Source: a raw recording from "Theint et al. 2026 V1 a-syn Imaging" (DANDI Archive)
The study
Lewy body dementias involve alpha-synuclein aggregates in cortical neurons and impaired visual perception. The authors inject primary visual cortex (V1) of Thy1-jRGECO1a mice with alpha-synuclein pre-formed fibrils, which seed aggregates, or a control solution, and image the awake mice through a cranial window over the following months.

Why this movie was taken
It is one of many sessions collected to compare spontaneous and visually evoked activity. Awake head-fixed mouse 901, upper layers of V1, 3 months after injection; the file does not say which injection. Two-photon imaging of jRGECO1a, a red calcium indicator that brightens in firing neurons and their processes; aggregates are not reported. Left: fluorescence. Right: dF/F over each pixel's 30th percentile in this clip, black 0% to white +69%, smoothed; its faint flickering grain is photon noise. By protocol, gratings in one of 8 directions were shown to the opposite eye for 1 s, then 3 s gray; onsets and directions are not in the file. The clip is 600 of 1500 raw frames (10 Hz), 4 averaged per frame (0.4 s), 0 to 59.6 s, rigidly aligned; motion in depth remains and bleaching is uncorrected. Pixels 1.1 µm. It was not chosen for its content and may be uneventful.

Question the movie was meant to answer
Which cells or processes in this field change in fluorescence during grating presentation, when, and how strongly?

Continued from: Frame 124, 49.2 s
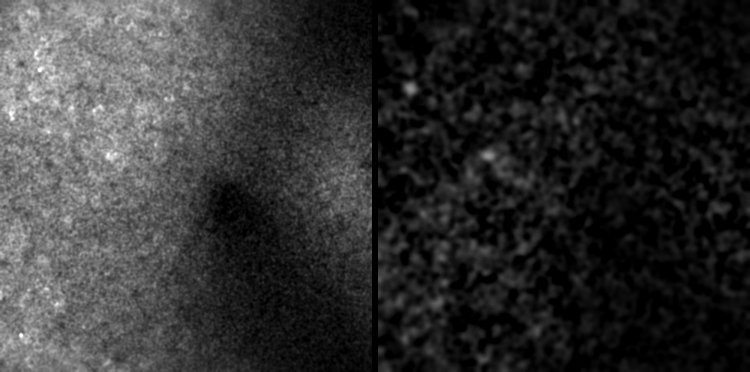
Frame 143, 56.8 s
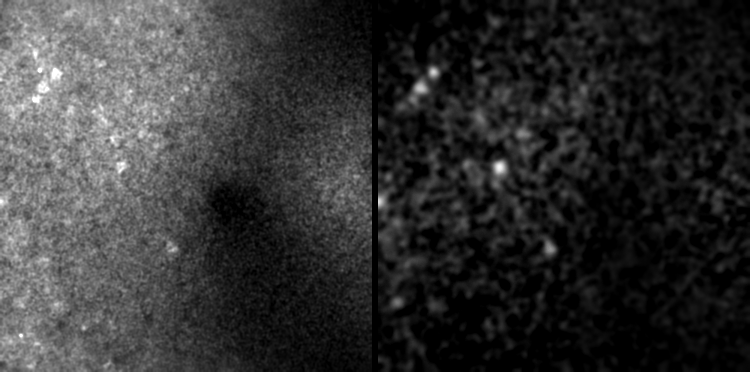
Firing is sparse until the soma just left of the shadow bursts at 56.4 s, reaching about 66% from 28% at 56.0 s and falling to 37% by 56.8 s; it was also weakly raised at 54.4 s. An upper-left soma saturates at 54.4 s. The same soma shows a dim-centred ring at 50.4 s with only a slight rise, and after its peak it halves by 54.8 s and is gone by 55.2 s while its ring stays visible in place, so calcium entry during a burst explains it better than focus. Another soma, farther down on the left, stands out in the single frame at 52.4 s.

The neuropil falls about 10% below baseline at 51.2 and 55.2 s, its two deepest troughs. The constantly bright puncta also dim at the first but not the second, so part of the first is probably optical. A 4 s spacing between two troughs does not by itself show a grating response. The possible onset at 49.2 s was not sustained.

From 56.0 to 56.8 s the neuropil rises, and by 56.8 s a compact soma left of centre, an upper-left pair and a left-edge cell join in, as shared input could produce.

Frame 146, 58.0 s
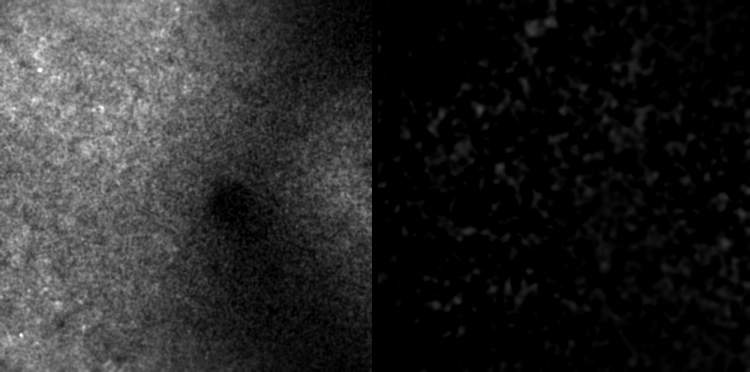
A soma above and left of the compact one is the best candidate for firing here, and the field then goes quiet in a single step. Little raised at 56.8 s, this soma saturates at 57.2 s, is clearly weaker by 57.6 s and leaves only a trace in place at 58.0 s, a course that fits a brief burst and calcium clearance. It appears to be the soma nearer the centre that did the same at 48.4 s. The compact soma roughly halves by 57.2 s and holds that level at 57.6 s, while the upper-left pair and left-edge cell largely fade and the soma just left of the shadow returns to baseline. A lower-left body builds to its peak at 57.6 s and is gone 0.4 s later.

The neuropil peaks at about 9% at 57.2 s, is still raised at 57.6 s, then drops below baseline across the field. Small constantly bright puncta keep their contrast through that step, and the indicator in these mice clears fast enough for most of the fall, so shared activity ending is the simpler reading; a small movement may add to it.

The raised neuropil matches the 4 s rhythm's prediction of 57.2 s, but after repeated misses it does not identify a grating response.

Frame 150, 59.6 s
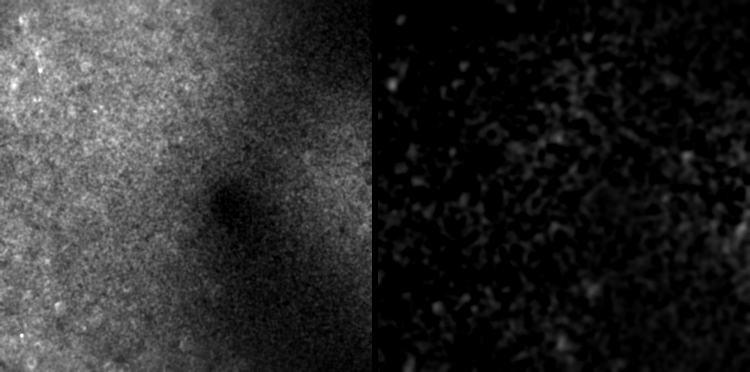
The field stays mostly quiet to the end of the clip, and a soma at the left edge is the one clear candidate for firing. It shows a faint rise at 58.4 s, is strongly raised and compact at 58.8 s, then weak at 59.2 s and lost by 59.6 s. Its outline remains faintly visible in place on either side of the peak, so a brief burst followed by calcium clearance is the likely reading.

A small body in the upper field, left of the shadow, holds a weak rise from 58.8 to 59.2 s as neuropil darkens to about 7% below baseline, so it does not simply follow the shared signal. By 59.6 s it is lost, while neuropil recovers slightly.

The stray-light pulse returns at 58.4 s without any broad neuropil rise beyond the light itself. The clip thus ends with brief, scattered candidate firing, and none of it can be assigned to a grating.

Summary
Excitatory neurons in upper V1 fire sparsely. Spikes admit calcium, which brightens jRGECO1a in somata and surrounding dendrites and axons. Raised calcium was brief and scattered, passing between neurons, with no cell active throughout. The soma just left of the shadow gave the best-supported repeated activity: it was raised at 0.8, 4.4–6.8 (by about 90%), 12.0–12.4, 22.4–23.6, 26.0–28.0, 42.4–42.8 and 56.4 s. Another soma left of centre stayed 50–60% up, with dips, from 14.4 to 17.6 s. A small body beside the dark zone flared at 0.0 and 33.2 s, a group of somata rose together at 38.0 s, and the field ended mostly quiet at 59.6 s.

Neuropil rose broadly but irregularly, by 9–19%, including at 5.2, 7.2, 9.2, 14.0, 22.4, 38.0, 48.0 and 57.2 s. Many falls took 0.4 s, which is compatible with calcium clearance: in upper-layer V1 cells of Thy1-jRGECO1a mice the signal halves in 110–180 ms (PMC6181368). Small constant puncta stayed sharp through most of the largest falls, arguing against large depth shifts, but dimmed at the 8.4, 43.6 and 51.2 s troughs, which are probably partly optical.

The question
The movie answers this partly. Even the dark shadow brightens every 4 s (2.4, 6.4, 10.4 ... 58.4 s), by roughly the same amount as lit tissue. This is probably stray light from the screen; it gives the grating cycle's phase, though not the exact onset or the direction. Once it is removed, neither the neuropil nor the onsets of soma rises are significantly locked to the 4 s cycle. The best candidate for a visual response is the ring-like neuron up and left of the soma by the shadow: five of its six clearest rises (3.2, 14.4, 18.4, 27.2, 39.6 but not 17.2 s) peaked within 1.2 s after the start of a light pulse. Other candidate firing includes the soma by the shadow, the compact soma left of centre (7.2–7.6 and 13.6–14.0 s) and the upper-left soma (54.4 s). Several exceed the display's 69% ceiling. With about two trials per direction, no preference and no effect of alpha-synuclein can be assigned.

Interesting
1. The soma just left of the shadow rises repeatedly at unequal intervals and at mixed phases of the light cycle, whereas its ring-like neighbour favours one phase. I am fairly confident both fire; that the neighbour is visually driven is a lead from six events, picked from about a dozen cells. The full recording, with stimulus onsets, directions and running or pupil measurements, would test both.

2. Many somata and the neuropil brighten and dim together, as at 38.0 s. A shared burst of input fits better than large depth movement, because constant puncta stay sharp, but small shifts are not excluded. A calcium-insensitive marker, volumetric imaging and locomotion tracking could separate them.

3. Small puncta in the lower left and upper left stay bright throughout with little dF/F change. They could be lysosomal jRGECO1a, reported in this indicator and in Thy1 lines (PMC4846379, PMC6181368), or lipofuscin; a point-scanned image makes a fixed camera-pixel defect unlikely. Their persistence is clear, their identity a guess. Imaging uninjected and indicator-negative mice, and staining for LAMP1 and phosphorylated alpha-synuclein, would distinguish these and check for any link to aggregates.

